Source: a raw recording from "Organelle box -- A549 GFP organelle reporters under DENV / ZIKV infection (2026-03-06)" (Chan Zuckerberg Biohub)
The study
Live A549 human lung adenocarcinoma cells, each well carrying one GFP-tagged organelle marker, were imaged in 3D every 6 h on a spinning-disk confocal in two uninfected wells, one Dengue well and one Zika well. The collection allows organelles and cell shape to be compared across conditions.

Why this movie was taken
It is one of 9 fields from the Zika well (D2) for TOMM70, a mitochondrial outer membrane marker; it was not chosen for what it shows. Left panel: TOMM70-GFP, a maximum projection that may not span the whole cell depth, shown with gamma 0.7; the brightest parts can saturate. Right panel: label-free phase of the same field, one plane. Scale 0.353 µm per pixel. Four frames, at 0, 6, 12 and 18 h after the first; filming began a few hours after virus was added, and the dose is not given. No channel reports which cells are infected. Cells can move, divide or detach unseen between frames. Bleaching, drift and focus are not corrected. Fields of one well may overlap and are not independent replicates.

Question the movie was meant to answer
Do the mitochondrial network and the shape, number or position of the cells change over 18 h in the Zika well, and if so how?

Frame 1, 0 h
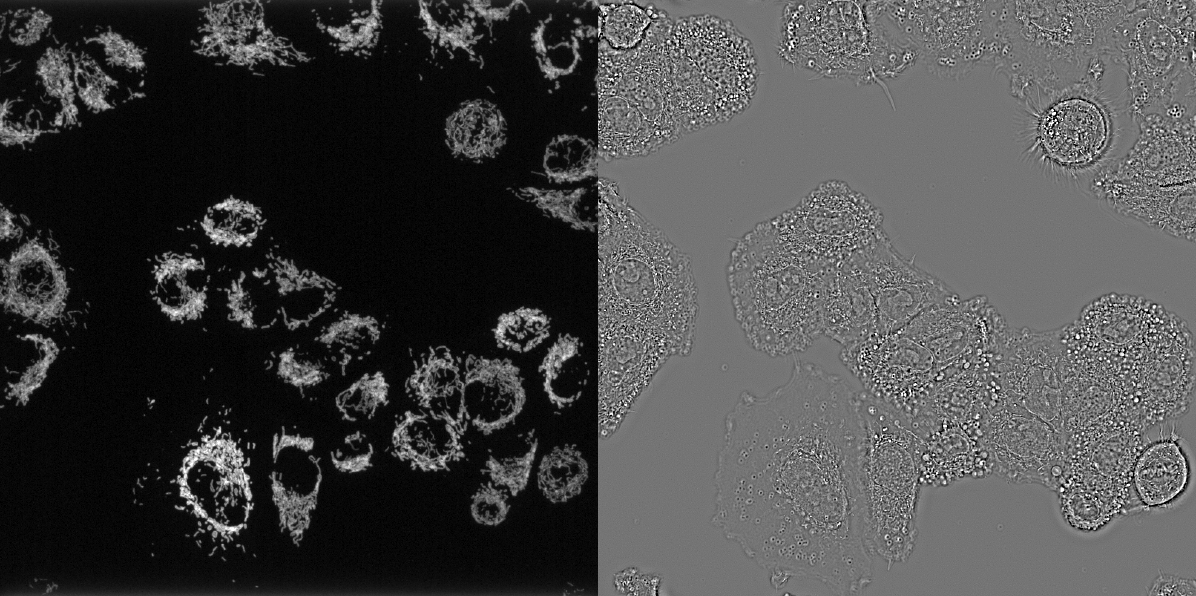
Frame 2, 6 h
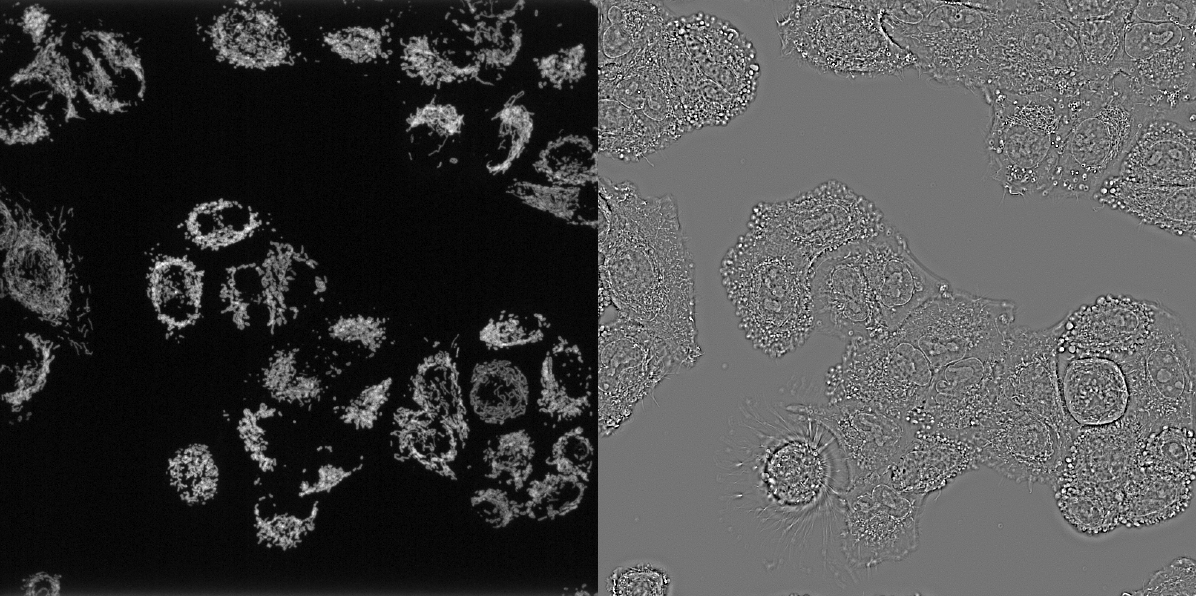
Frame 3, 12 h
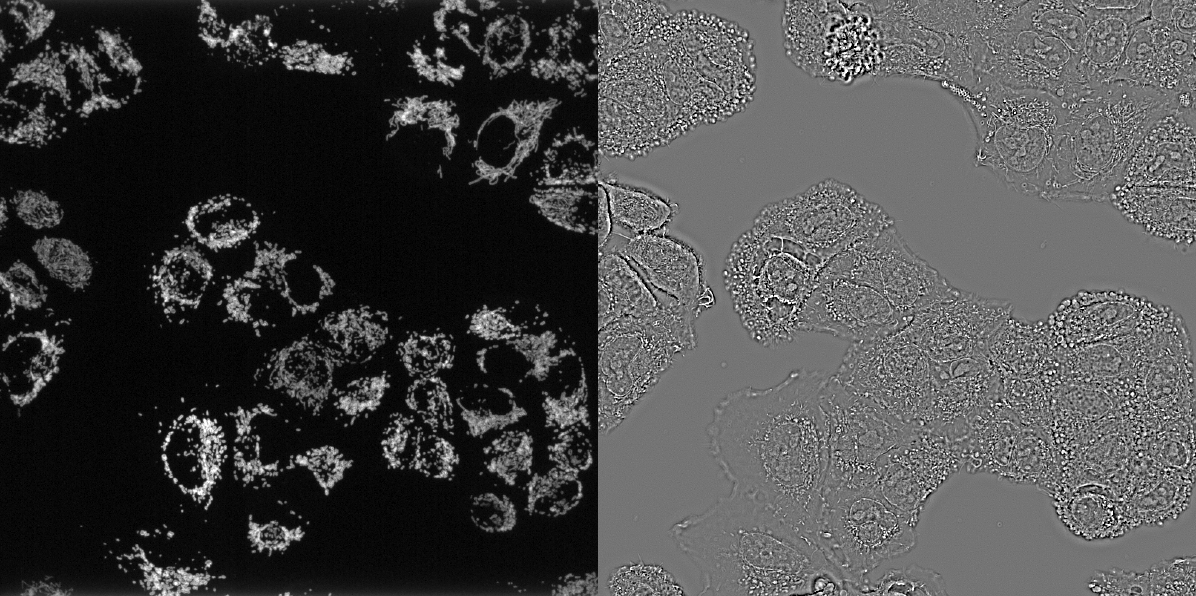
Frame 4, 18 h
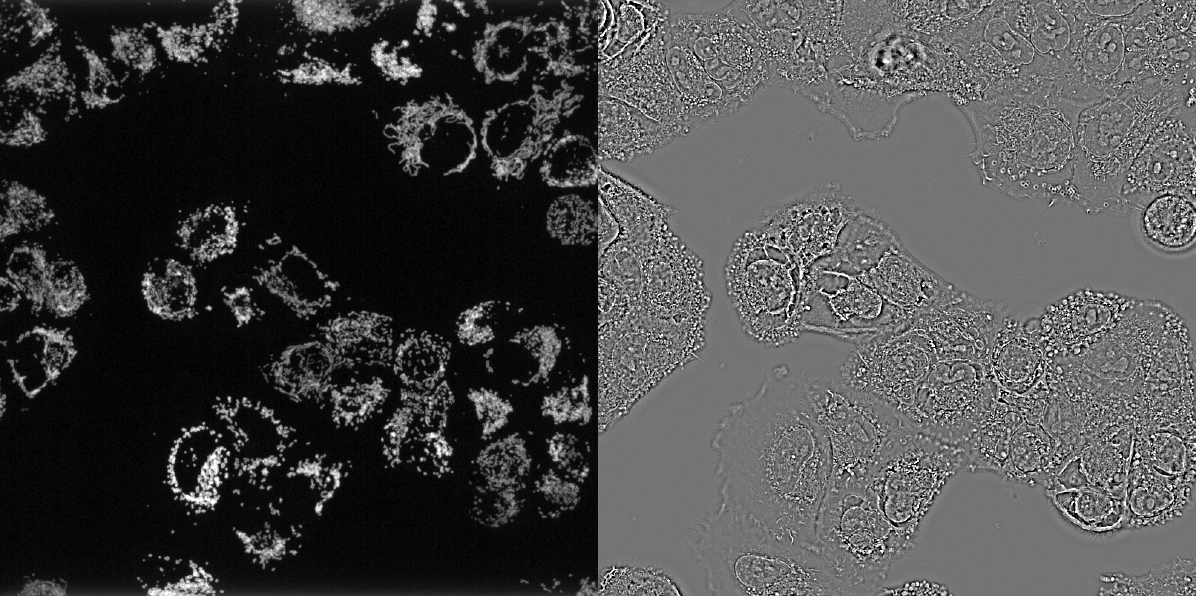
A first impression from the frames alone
Clear perinuclear compartments spread from one cell to touching neighbours within 6 h. At 12 h, phase shows sharply bounded clear compartments around one nucleus. At 18 h the adjoining cells have them too, while cells further along the island mostly look ordinary. The patchy, neighbour-linked onset is more informative than the vacuoles alone. Zika is known to swell ER into vacuoles in other cell types. Spread between neighbours, shared ancestry, macropinocytic or endolysosomal swelling, and cell-in-cell structures all remain possible, because neither infection nor the compartment membrane is labelled.

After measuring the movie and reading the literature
Zika-well cells gain clear compartments at scattered sites
In one Zika well, clear walled spaces appear beside the nuclei of some lung cells between 6 and 18 h of filming (6 of 43 cells clearly so in this movie at 18 h), at several separate places, so the pictures do not show that the change passes from one cell to its neighbours.

First, what failed. Spread from cell to neighbour is not shown. In this movie I labelled 6 of 43 cells as clearly compartmented at 18 h (11 of 43 leniently), and neighbour clustering is not significant at either radius (p=1.0 and 0.18 strict; 0.43 and 0.06 lenient). ZIKV_6 suggests clustering (5 of 40 cells: p=0.006 and 0.001 strict; 10 of 40: 0.16 and 0.02 lenient), but with uncorrected, unblinded labels and mostly one group of three cells. Infection, membrane identity and ancestry cannot be read from these data.

What is seen: the left-end cells have no such spaces at 0 and 6 h. At 12 h one cell has a septated arc above its nucleus. At 18 h the cell above has small dark holes and the cell to the right has a walled pocket. In the same interval another cell about 138 µm away gains a crescent, which could be a border gap, and by 18 h more sites appear. Separate sites make a single source unnecessary.

The mitochondrial evidence is mixed. The 18 h arc has almost no signal (8 against 6 in medium), but the 12 h arc polygon has as much as the nucleus (42 and 39), and the neighbour's pocket is intermediate at 20. GFP is a maximum projection, so mitochondria above or below can hide an empty space; it cannot create the phase walls. Phase is one plane, so overlapping cells or a changed plane can make spaces appear, merge or vanish, and four frames 6 h apart can miss movement. Background noise is steady.

Spaces of this kind are seen by eye in three of three Zika fields, all from one well, and not in two uninfected fields of one well or convincingly in one Dengue field. The wall index almost triples in two Zika fields and ends lower in uninfected and Dengue fields than it began, but ZIKV_3 does not rise and Dengue began at 67. A well effect remains possible.

Best reading: known Zika-type vacuolation, probably of ER, starting at several sites. This is inference. The nearest opened paper shows vacuoles in Zika-infected neural progenitors at 9-16 h, with 217 of 247 infected cells affected; myoblasts show it too. The record has no paper. A549 live imaging of it is the modest remainder. One ZIKV_6 cell that seems to lose its spaces is a lead, not a result.

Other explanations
1. Gaps, folds or cell-in-cell spaces between overlapping or contracting cells, about 20-25% as the main cause. For: the neighbour's pocket, the right-end triangles and the second 12 h focus run along apparent borders; flat smooth cytoplasm was already there at 12 h. Against: the 12 h arc lies within one cell's rim.
2. Macropinocytic or endolysosomal swelling, about 10%. For: A549 cells vacuolate this way under a drug (PMC9267113, abstract only). Nothing here separates it from ER.
3. Effect of the well unrelated to virus (medium, density, handling), about 5-10%. For: one Zika well only. Against, weakly: two fields of one uninfected well and one Dengue field lack it.
4. Transmission of virus or of the vacuolated state between neighbours, about 10% as the cause of the pattern and not exclusive with the main reading. For: clustering in ZIKV_6. Against: no significant clustering in the main movie and separate foci in the same 6 h interval. Sister cells or a shared first inoculum give the same clusters; neither was traced.

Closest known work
Nearest paper opened: PMC9555206 (passages). Zika-infected human neural progenitors have membrane-delimited vacuoles by EM at 9 and 16 h, and 217 of 247 infected cells are vacuolated; it links the effect to infection. Differs: other cell type, fixed cells, no neighbour analysis in the passages read.
PMC7508361 (passages opened): vacuolation with ER change in Zika-infected myoblasts at 48 h. Differs: cell type, time, no live record in the passages read.
PMC5470047 (Monel et al. 2017; could not be opened): massive vacuolization and paraptosis-like death with Zika, in HeLa cells, fibroblasts and astrocytes according to a check.
PMC9431523 (abstract opening only): Zika cytopathic kinetics in A549 by impedance. PMC13288479 (abstract opening only): replication vesicles cluster on one side of the nucleus in A549. PMC10723532 (abstract opening only): Zika nanotubes carry virus to neighbours.
Left as new: at most a live label-free record of such spaces in A549, without proof of infection or ER origin; whether an A549 vacuole paper exists was not settled by two A549 searches.

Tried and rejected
The blob threshold of a check gave ridge counts near zero even in fields with visible walls, so its ridge output was discarded. Its dark-area output rises in all three Zika fields (64.5 to 111.1, 62.2 to 104.6, 63.7 to 77.2) and falls in the others, but Dengue starts at 104.4, so it is not specific. The ridge detector picks out visible walls and also mitotic cells and borders; kept as a trend only. Bright-walled cells in an uninfected field at 12 h look like a rounded, probably post-division, pair. Dengue dark bodies and spaces between cells were not counted as septated perinuclear compartments; that is a judgement by eye. Correction: the first version omitted the 21 µm join-count results, all now given, and stated the mitochondrial exclusion too strongly. Not run: blinded counts, counts in ZIKV_3 and controls, clustering in Dengue or uninfected fields, lineage tracing, the other uninfected well. Not possible here: infection and membrane labels.

